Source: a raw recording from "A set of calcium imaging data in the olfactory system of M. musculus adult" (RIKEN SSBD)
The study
In vivo two-photon calcium imaging of the adult mouse olfactory system, from sensory neurons to mitral/tufted (M/T) cells, comparing activity during nasal airflow (natural breathing, artificial sniffing or continuous flow) and during odors.

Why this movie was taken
It is one of several "on running wheel" recordings, made as fast narrow strips so that single sniff cycles can be followed. It shows the olfactory bulb of a living Thy1-GCaMP6f mouse (brighter when calcium rises); that the signal comes from M/T dendrites in glomeruli is inferred. Awake natural breathing is inferred from the file name, although the archive title says artificial sniffing. No odor is listed and sniff times are unknown. Both panels show the same 433 x 24 µm strip, 0.66 µm per displayed pixel. Top: fluorescence, fixed contrast, lightly smoothed. Bottom: dF/F against the mean of the whole movie, not a pre-stimulus baseline, blurred by 5 µm: black no change, red +30%, yellow +80%, white +150% or more, blue -25%, cyan -50%. The detector offset was not subtracted. 444 frames, 0.034 s apart, cover 60.0 to 75.0 s of a 480 s recording. Motion and bleaching are uncorrected, so either could change brightness.

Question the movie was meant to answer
Does calcium in this strip change over time without a listed odor, and if so, where, and is there any rhythm?

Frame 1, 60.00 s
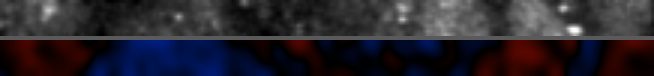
Mitral and tufted (M/T) cells carry the olfactory bulb's output, and this strip probably crosses their apical dendritic tufts in several glomeruli. In the mouse, sensory neurons expressing the same odorant receptor converge on a glomerulus and release glutamate onto these tufts, while local interneurons shape the response. Each inhalation can drive this input even without added odor, because ambient odorants and, in many sensory neurons, airflow itself activate the nose. Spikes and synaptic input raise dendritic calcium, which GCaMP6f reports with a decay of a few hundred milliseconds, so rapid sniffs may blur together. The recording asks whether calcium here rises and falls with breathing, and whether glomeruli do so together.

At this moment the dendrites show no strong, shared activation. Diffuse patches tens of micrometres wide, separated by dimmer gaps, fit glomerular neuropil; the small bright spots could be thick dendrites or cell bodies. One domain roughly 100 µm across sits modestly below its own movie average, while neighbouring patches sit slightly above theirs, all well under +30%. The low domain may therefore be between bouts of activity, although the average includes those bouts and brain motion could contribute. One frame cannot reveal rhythm or breathing phase.

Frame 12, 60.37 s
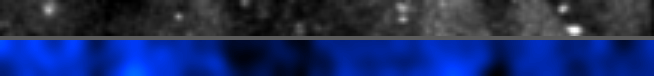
Calcium in the M/T tufts is sliding into a trough shared by several glomeruli. The patches that sat slightly above their averages, including the bright neuropil beside the brightest spot, fell below within about 70 ms. The earlier low domain recovered partly near 60.24 s, then sank with the rest. Most neuropil is now about 12-20% low and still falling, so that domain no longer stands apart, although a dim middle stretch remains within about 5% of its average. Because the reference is the whole-movie mean, this implies brighter periods at other times.

A likely cause is a pause between inhalations: glutamate release from sensory axons wanes, M/T firing slows, and calcium is pumped out and buffered. Inhibition by local interneurons could help, but is not seen here. The initial drop of up to 20% over 140 ms is within reach of GCaMP6f decay, and the compact spots keep their places and sharpness, so a change of focus is not needed to explain it. One decline does not establish a rhythm.

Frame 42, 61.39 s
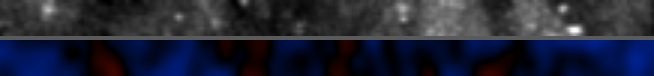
M/T tufts in several glomeruli now probably receive a fresh burst of input, because dendritic calcium recovers almost together after about a second of low activity. The brightest neuropil first sank to about 30-35% below average by 60.54 s, rose by roughly 10% near 60.71 s, then fell again to 35-40% below at 61.25 s. Nearly all neuropil then returned to within 10% of average in about 140 ms. Neuropil toward the far end, next to the dim middle, had begun recovering near 61.15 s, so onset is not perfectly uniform.

A renewed inhalation, with sensory axons releasing glutamate and M/T cells firing, could explain this; GCaMP6f rises fast enough. The compact spots brighten too, the brightest by about a third as much as the neuropil and the paired spots by about half, which argues against a uniform brightness artefact. The dim middle changes least, but the unsubtracted offset shrinks its dF/F. Mice sample air at 2-12 Hz when awake (PMC7378796), so this trough may span several breaths rather than one pause. The rebound near 60.71 s is too small to establish rhythm.

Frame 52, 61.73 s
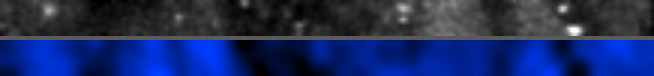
M/T tufts end this brief bout of activity together: sensory input has probably waned, so the dendrites are clearing calcium again. Their recovery peaked at 61.5-61.6 s, only about 5-10% above average in the brightest neuropil and at the far end. By 61.73 s most domains had fallen to roughly 12-20% below. The fall was slightly staggered: the far third peaked first, at 61.52 s, and was about 10% low by 61.66 s, when the larger bright domain was still within 5% of average; that domain followed within about 35-70 ms. Different receptor inputs or local inhibition could cause this, but the lag is only one or two frames.

From the low at 61.25 s, the rise and fall took about half a second, which could be one slow breath or several fast ones blurred together. The loss, about 20% in 170 ms, is no faster than GCaMP6f decay can allow, and the compact spots keep their places and sharpness while the brightest barely dims. One such cycle still does not establish a rhythm.

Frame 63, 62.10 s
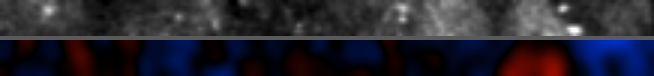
A second bout of input is probably reaching the M/T tufts, this time with clear differences between domains. Dendritic calcium first kept falling, to about 30% below average in most bright neuropil by 61.86-61.90 s, probably as sensory drive stayed low. Neuropil at both strip ends began recovering by 61.96 s, including that beyond the brightest spot. Between 62.03 and 62.10 s, the domain about 40 µm wide beside that spot jumped from 22% below average to about 10% above, up to 17% in its strongest part. The larger bright domain only regained its average, while neuropil just beyond the spot was still about 10% low.

Glomeruli with different receptor inputs or local inhibition could respond this unequally to one inhalation. The compact spots hold their places and nearly all domains rise by 10-30%, so one shared input with unequal strength is a fair reading, although slight depth motion could sharpen so fast a jump. Troughs near 61.25 and 61.88 s are about 0.6 s apart, but two do not establish rhythm.

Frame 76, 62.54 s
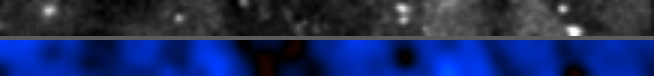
M/T tufts complete a second bout of activity, and different glomeruli take their turns. The domain beside the brightest spot peaked first, nearly 25% above average at 62.13-62.17 s, as neuropil beyond the spot jumped from below average to about 10% above. The far third had recovered early but stalled near average; its main rise came at 62.23-62.30 s, to roughly 10-20% up. The first domain had meanwhile dipped, then rose again to almost +20% at 62.35 s, so it was activated twice about 0.2 s apart. By 62.54 s most domains were about 15-20% low.

The lag of roughly 150 ms between domains fits receptor-specific input timing or local inhibition, and is hard to explain by a uniform depth shift. The double peak could reflect two quick breaths that other domains blurred together. The brightest spot falls too, but only from about +13% to its average, so the dimming is unequal and not a simple loss of light.

Lows near 61.25, 61.88 and 62.55 s are 0.6-0.7 s apart (about 1.5 Hz). That is slow for awake breathing; quiet breathing or artificial sniffing remain possible.

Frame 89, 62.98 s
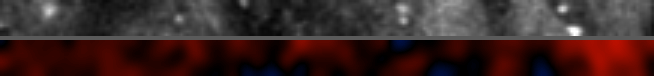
A third and much stronger burst of input probably reaches the M/T tufts, and it recruits glomeruli in sequence. Neuropil at the end farthest from the brightest spot began recovering by 62.61 s. By 62.67 s that whole third of the strip was about 45-55% above average, ending at a sharp edge likely to be a glomerular border. It peaked at 62.74 s at about +65-70%, with patches near +90%, while the large bright domain and its neighbour reached about +40-45%. Neuropil beyond the brightest spot peaked last, at +44% near 62.81 s, and stays highest now, about 17% up, as the rest nears average. Calcium signals halved in about 140-170 ms, which fits GCaMP6f decay once drive wanes.

A more vigorous inhalation or richer ambient odor could explain the larger response. The far end started early in both bouts but peaked late last time and early now, so fixed receptor timing alone is insufficient. The spots brighten with the neuropil and keep their places, so refocusing is an unlikely cause. This peak follows the second bout by about 0.45-0.6 s, supporting a recurring but variable interval.

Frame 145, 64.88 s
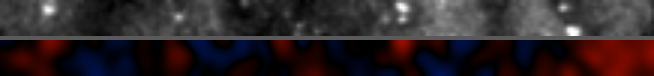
M/T tufts now cycle at modest strength, and glomeruli toward the two ends are only partly out of step. Neuropil beyond the brightest spot cooled to near average by 63.2 s, then rose to about 20% up at 63.3-63.5 s. The far end joined it, also about 20% up at 63.42 s, so that bout was shared. Later they diverged: neuropil beyond the spot fell about 15% low at 63.76 s as the far end climbed again, rose to 25% up near 64.18 s, dipped at 64.67 s and is up once more. Neuropil inside the far third's sharp border tended to do the reverse, slightly low at 64.16 s and 15% up at 64.54 s. The large bright domain stayed mildly raised from 63.93 to 64.57 s, with a brief return to average near 64.15 s.

In other work, mitral and tufted cells lock to different sniff phases even without odor (PMC7378796), which could explain such differences. The compact spots sharpen and soften about four times a second here, so the tissue moves rhythmically, perhaps with breathing or stepping, but the neuropil does not follow that rhythm.

Highs beyond the spot are about 0.75 s apart, longer than the earlier spacing.

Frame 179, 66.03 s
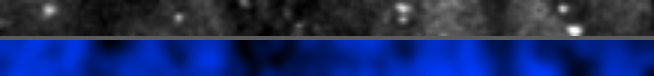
M/T tufts at the two ends come back into step, ending a longer bout of activity together as sensory input probably wanes. The far third was roughly 10-15% low at 65.11 s. The large bright domain led the recovery, about 10-15% up by 65.25-65.35 s; neuropil beyond the brightest spot followed by 65.38 s, that inside the sharp border by 65.45 s, and the domain beside the spot by 65.52 s. All then peaked within about 70 ms of each other, at 65.75-65.82 s, roughly 20-25% up. Within the next 210 ms nearly all the neuropil fell to 15-20% below average, so the partial alternation seen earlier is not a fixed property of these glomeruli.

Overlapping inhalations could have kept glutamate release and calcium raised until a longer pause; the large domain's small peaks at 65.35, 65.49 and 65.76 s, 0.15-0.3 s apart, would fit breath-by-breath input. GCaMP6f decay can allow the fall. The brightest spot dims with the neuropil, but less than half as far, and the spots stay sharp, which favours calcium clearance over refocusing.

The far third's last low was 0.9 s ago and calcium is still falling, so spacing is looser than 0.6-0.7 s.

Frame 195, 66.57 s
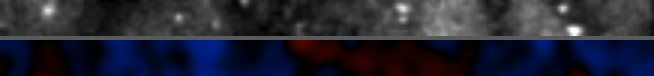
M/T tufts lose still more calcium before a weak, uneven recovery, probably because a longer gap in sensory input gives way to a modest new bout. The large bright domain and the domain beside the brightest spot sank to about 33% below average at 66.20 s, while the brightest spot fell only about 8%, favouring clearance of calcium from the tufts over an even loss of light.

The large domain and the far third began recovering by 66.26 s, then paused at about 20% below average until 66.37 s. Neuropil beyond the brightest spot was still 26% low at 66.40 s, then came much of the way back, to 10% low, within 70 ms. By 66.57 s only the far end, the large domain and neuropil toward the dim middle have regained their averages; the other neuropil remains about 5% low. Unequal receptor input or local inhibition could explain this. The brightest spot and the paired spots flickered upward for a single frame at 66.47 s, so slight motion may have sharpened that step.

The far third's lows at 65.11 and 66.20 s are about 1.1 s apart, so the spacing is becoming less regular.

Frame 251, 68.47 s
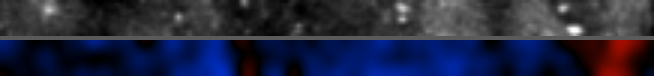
M/T tufts go through one long strip-wide bout, then a second that recruits only some glomeruli. The far end led, about 30% up by 66.74-66.81 s, while neuropil beyond the brightest spot was still slightly low. The large bright domain and its neighbour peaked at 67.01 s, about 20-25% up, and a smaller rise near 67.3 s was strongest beyond the spot. Most neuropil was then about 10-20% low by 67.52 s, probably as sensory drive lapsed and the dendrites cleared calcium.

Neuropil beyond the brightest spot regained its average first, by 67.8 s; the far third peaked briefly at 67.92 s as the domain beside the spot only began to rise. That domain reached 15-20% up at 68.09-68.16 s, and neuropil beyond the spot about 30% by 68.23-68.33 s, while the large bright domain stayed slightly low. Now only neuropil beyond the spot remains about 12% up. Changing ambient odor or local inhibition could select it. The compact spots stay sharp and in place, so tilt is unlikely.

The shared lows at 66.20 and 67.52 s are 1.3 s apart, but the bout between them held three smaller rises about 0.25-0.3 s apart, which quick successive breaths could produce.

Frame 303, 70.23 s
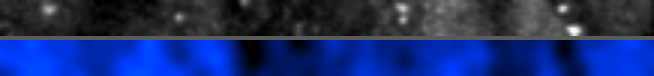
M/T tufts across the strip probably receive a burst of input, but brain movement interrupts the view before they go quiet again. The domain beside the brightest spot led, about 30% up by 68.67 s, and by 68.77 s nearly all neuropil except the dim middle was roughly 10-25% above average with the compact spots still in place, so a shared calcium rise is likely. At 69.07 s that first domain reached about +45%, but several spots were already fading. At 69.35 s familiar spots vanished and new ones appeared, so the focal plane was now crossing different cells or dendrites. The patchwork then cannot be read as calcium.

The original spots were back by 69.65 s with most neuropil 12-21% up, and the large bright domain reached 30% at 69.75 s, suggesting that activity continued through the movement. Running or a posture change could cause both faster sniffing and brain motion, but neither was measured. Neuropil then fell to about 15-25% below average by 70.02 s and is still 12-23% low, apart from a weak rise in the large domain near 70.12 s. The spots stay sharp, fitting waning input and calcium clearance. This is the only stretch so far in which the spot pattern is lost, and it adds little evidence for rhythm.

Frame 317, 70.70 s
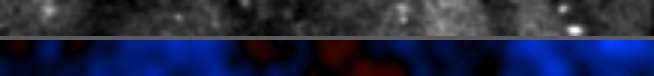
M/T tufts stay quiet for roughly another 0.4 s, then some glomeruli probably receive renewed input. Most neuropil held about 15-30% below average through 70.63 s, lowest near 70.33-70.40 s. The large bright domain, its neighbour and neuropil toward the dim middle rose together by 10-15% at 70.43-70.50 s and sank again by 70.63 s, perhaps after a weak inhalation; the far third hardly changed. A longer pause in breathing, or lingering inhibition after the preceding bout, could hold calcium down.

In the last 70 ms, the large domain and the far end return close to average, and neuropil between the paired spots and the dim middle just passes it. The domain beside the brightest spot, neuropil beyond it and neuropil inside the far third's border remain about 12-16% low, so recruitment is again unequal. Quick GCaMP6f rise allows this, but the paired spots and two far-third spots soften slightly as neuropil brightens, so a small depth shift may contribute. This onset is too recent to add to the rhythm.

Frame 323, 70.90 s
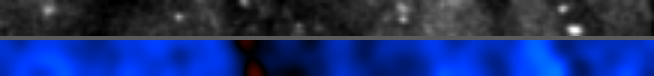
M/T tufts probably received only a weak, brief input, because the recovery stalls and calcium drops again within about 0.2 s. The large bright domain and the far end held close to average until 70.80 s, and neuropil beyond the brightest spot joined partly from 70.73 s. The domain beside that spot rose only to about 12% low, so recruitment stayed unequal. Neuropil inside the far third's border sank first, about 15% low by 70.80 s. Now most neuropil is about 20-25% low and the neighbouring domain nearly 30%, probably as glutamate release wanes or local inhibition cuts the response short.

The patch near the paired spots that rose at 70.70 s faded as those spots sharpened by 70.77 s, so focus probably contributed to it. The large domain stayed up with the spots sharp, favouring some real calcium signal. The brightest spot dims with the fall, from about 3% to 15% low, but less than the neuropil around it.

Dips near 70.36, 70.63 and now are only about 0.27 s apart, faster than the earlier 0.6-0.7 s and within the range of awake breathing, though three weak dips are not a rhythm.

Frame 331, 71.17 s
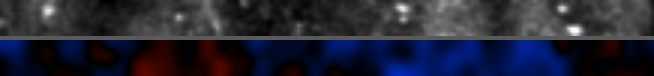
M/T tufts probably receive another modest burst of input, led this time by glomeruli toward the two ends of the strip. Most neuropil was at its low at 70.90-70.97 s, when neuropil beyond the brightest spot reached about 25% below average and the domain beside the spot nearly 30%. Neuropil beyond the spot regained much of its loss by 71.00 s, paused, then reached its average by 71.17 s. Neuropil inside the far third's sharp border recovered more gradually, then rose just above average in the last 70 ms, up to 10% in places, while a thin process at the border, perhaps a dendrite, brightened with it.

The large bright domain, which led several earlier recoveries, was still 18% low at 71.14 s and is about 10% low now, as is its neighbour. Different receptor input or local inhibition could shift this order from breath to breath. The compact spots hold their places and stay sharp, so large motion is unlikely, though slight tilt could add to the difference. The deeper lows at 70.36 and 70.94 s are about 0.6 s apart, but the smaller dip between them at 70.63 s makes this cycle ambiguous.

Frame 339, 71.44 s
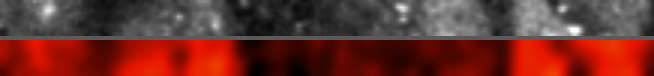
M/T tufts toward the two ends of the strip probably receive strong, sustained input, as the burst under way at 71.17 s keeps building. Neuropil beyond the brightest spot leads, about 20% above average by 71.28 s and just over 30% now. The far third follows, reaching about 28% inside its sharp border and 20% at its outer end. The domain beside the brightest spot climbs slowly, then jumps from about 19% to 31% up in the last step. The large bright domain, which reached about +45% in the 62.74 s burst, has climbed to only about 12% up.

A vigorous inhalation, or quick sniffs whose calcium signals add up, could cause this climb. Unequal receptor input or local inhibition could hold the large domain back. The compact spots stay in place and sharp, and the brightest rises too, to about 14% up, less than half as much as the neuropil beside it. That unequal gain favours calcium over an even change in light, although light from the surrounding neuropil may feed the spot's signal. Calcium is still high, so this cycle has no clear peak yet.

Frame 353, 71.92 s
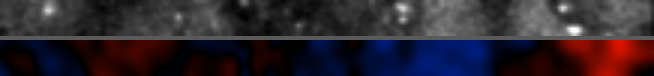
M/T tufts pass the peak of this strong burst and release it glomerulus by glomerulus, probably as sensory drive fades at different times. The domain beside the brightest spot peaked first, at about 43% above average (up to 55% in places) at 71.51 s. The far third's inner neuropil reached nearly 40% at 71.55 s, and the large bright domain about 23% at 71.55-71.58 s, so it was delayed by only 35-70 ms but clearly weaker. It then fell to about 10% below average by 71.88 s, lowest of the domains. Neuropil inside the far third's sharp border stayed about 25% up until 71.75 s, then dropped below 10% within 100 ms.

Neuropil beyond the brightest spot sagged to about 15% up, then regained 35% at 71.78-71.82 s while most other domains sank. That favours separate input, or release from local inhibition, over one shared decay. The compact spots hold position, but the paired spots dim briefly at 71.82 s, so tilt may sharpen this contrast. The shared peak near 71.55 s follows the weak one near 70.73 s by roughly 0.8 s, again a loose interval.

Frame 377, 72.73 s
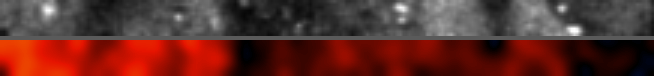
M/T tufts probably receive a new burst of input that passes between glomerular domains, then persists mainly in the far third. Calcium inside the far third's sharp border first fell to about 10% below average by 72.05 s. The domain beside the brightest spot led, about 30% up by 72.16 s while the far end was still about 7% low, and peaked again at 72.33 s. The far third's inner neuropil reached nearly 30% at 72.29-72.43 s, neuropil beyond the spot about 26% at 72.43 s, and the outer end climbed last, to about 35% at 72.70 s. Most other domains have eased to 10-15% up, and neuropil beyond the spot is near average.

Overlapping sniffs or prolonged odor input could sustain the far third while other tufts clear calcium. The compact spots now soften and sharpen about nine times a second, so the tissue is shaking quickly, perhaps from rapid sniffing, stepping or the heartbeat. The leading domain brightens as the spots soften, so focus probably inflates its quick peaks; inner far-third neuropil shows no such link, favouring real calcium there. The leading domain's peaks at 71.51, 72.16 and 72.33 s are unevenly spaced, fitting no single cycle.

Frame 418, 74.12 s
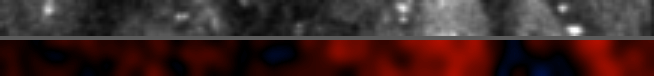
M/T tufts probably receive overlapping bursts of input, because different glomeruli stay raised in turn and return together to near average only briefly, at 72.93 s. Calcium in the far third had by then fallen from about +30-35% to about +5%, as expected when drive ends. The large bright domain and its neighbour then led, reaching about 15-25% up at 73.10-73.21 s, and the far third followed at 73.41 s, about 20-25% up. Neuropil beyond the brightest spot stayed out of this bout, down to about 10% low at 73.37 s, then crept above average and reached 13% up by 74.12 s. The large domain dipped near 73.7 s and peaked again at about +30% at 73.98 s, while the neighbouring domain had already dropped back and the far third was fading.

Rapid sniffing could fuse calcium signals in the large domain, while local inhibition may delay the outlying tufts. The spots keep flickering quickly until about 73.3 s, and one gains a companion at the end, so slight tilt may contribute. The far third's highs near 72.7 and 73.4 s are about 0.7 s apart, but its outer end rises again by 73.75 s, so the spacing is not fixed.

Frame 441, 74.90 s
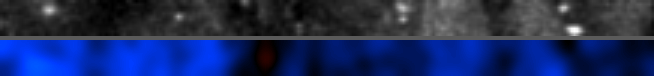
M/T tufts probably lose their sensory drive one glomerulus at a time, then fall quiet across the strip. All domains first dipped together within about 100 ms, to 2-11% below average at 74.32 s, but the spots softened then, so focus may contribute. The large bright domain recovered to 10-15% up by 74.42-74.59 s and neuropil inside the sharp border to nearly 10% at 74.53 s, while the domain beside the brightest spot sank to about 16% low before briefly regaining its average, and neuropil beyond the spot stayed slightly low. By 74.76 s nearly all neuropil was 11-24% low. The far third is still falling, now 21-23% low, while neuropil beyond the spot has partly recovered.

The brightest spot dims by only about 10%, less than the neuropil, and the spots are sharp again, favouring calcium clearance over refocusing.

Near its end, the movie supports recurring calcium changes in neuropil without a listed odor, with shifting glomerular order. Strip-wide peaks have come 0.4 to 1.5 s apart, about 0.9 s on average, with no dependable frequency across domains. Without sniff times, any link to breathing remains a guess.

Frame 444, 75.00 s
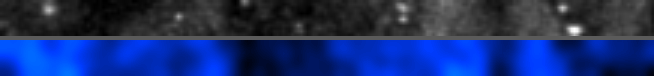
M/T tufts sink deeper into this shared trough as the movie ends, probably because sensory input has not yet returned and the dendrites keep clearing calcium. The large bright domain, last to lose its activity, falls from about 15% to 25% below average over 100 ms, and the domain beside the brightest spot reaches a similar low. The outer end of the far third is lowest, about 28% down. Neuropil beyond the brightest spot slips back to about 10% low, so its partial recovery did not continue.

The compact spots hold position and sharpness. They dim as well, the brightest to about 12% and the paired spots to about 20% low, which real calcium loss or fading light from the neuropil around them could explain, but a change of focus is not needed. A pause between inhalations or lingering local inhibition could explain the quiet. The floor may lie beyond the recording, so this trough cannot refine the spacing of bouts, and their link to breathing remains untested.

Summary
Olfactory sensory neurons probably drive mitral and tufted (M/T) tufts in several glomeruli, raising dendritic calcium that falls as glutamate release wanes. In this strip, neuropil calcium repeatedly rises and falls without a listed odor. After weak bouts near 61.56 and 62.1-62.3 s, separated by lows near 61.88 and 62.55 s, a stronger one reached about +65-70% in the far third at 62.74 s. At 63.42 s both ends were raised together, then partly diverged until about 64.9 s; all domains peaked together near 65.8 s and fell to about 30% low by 66.20 s. At 68.3-68.5 s only neuropil beyond the brightest spot stayed raised. Brain movement changed the focal plane at 69.04-69.58 s, then calcium fell and stayed mostly low from 70.0 to 71.1 s. A strong bout peaked near 71.55 s, and overlapping bouts followed until about 74.6 s. The glomeruli then quietened, ending in a shared trough at 75.00 s. Inhalation and local inhibition could produce these patterns, but neither was measured.

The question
Partly answered. Calcium very probably changes without a listed odor, mainly in neuropil of the far third, the large bright domain, its neighbour and the region beyond the brightest spot. These regions mostly rise and fall together, and 68.30 s shows a local response. The spot pattern is lost only at 69.04-69.58 s, so focus cannot explain most bouts. The brightest spot is no steady reference: it follows the neuropil at about 40% of its amplitude, and display clipping hides this in the fluorescence panel. Its smaller swing, and the dim middle's, still argue against an even change in light, though surrounding neuropil and the offset affect them. Shared bouts come 0.4-1.5 s apart, about 0.9 s on average; no frequency stands out reliably in all domains. In other work, awake M/T population activity follows sniffing even without odor (PMC3610170). The movie cannot make that link without sniff times.

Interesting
1. The order of glomerular recruitment changes between bouts: the far third leads at 62.67 s but trails the neighbouring domain at 72.16 s. Changing ambient odor or local inhibition could set the order. Moderately sure of the first; small, fast focus changes accompany the second. Recording breathing with fast volumetric imaging, in clean air and after blocking inhibition, would test this.

2. The far third's activity stops at a sharp edge at 62.67 and 71.44 s, beside the dim middle. This may be a glomerular border separating tufts with different receptor input. Fairly sure of the edge, less of its identity. Labelling sensory axons or mapping odor responses would test it.

3. The tissue itself moves rhythmically: the compact spots sharpen and soften about four times a second at 63-65 s and about nine times a second at 72-73.3 s. Breathing, stepping or the heartbeat could do this. If the slower movement is breathing, one calcium bout spans several breaths. Fairly sure of the movement, low confidence in its source. Recording airflow, wheel motion and heartbeat together would decide.

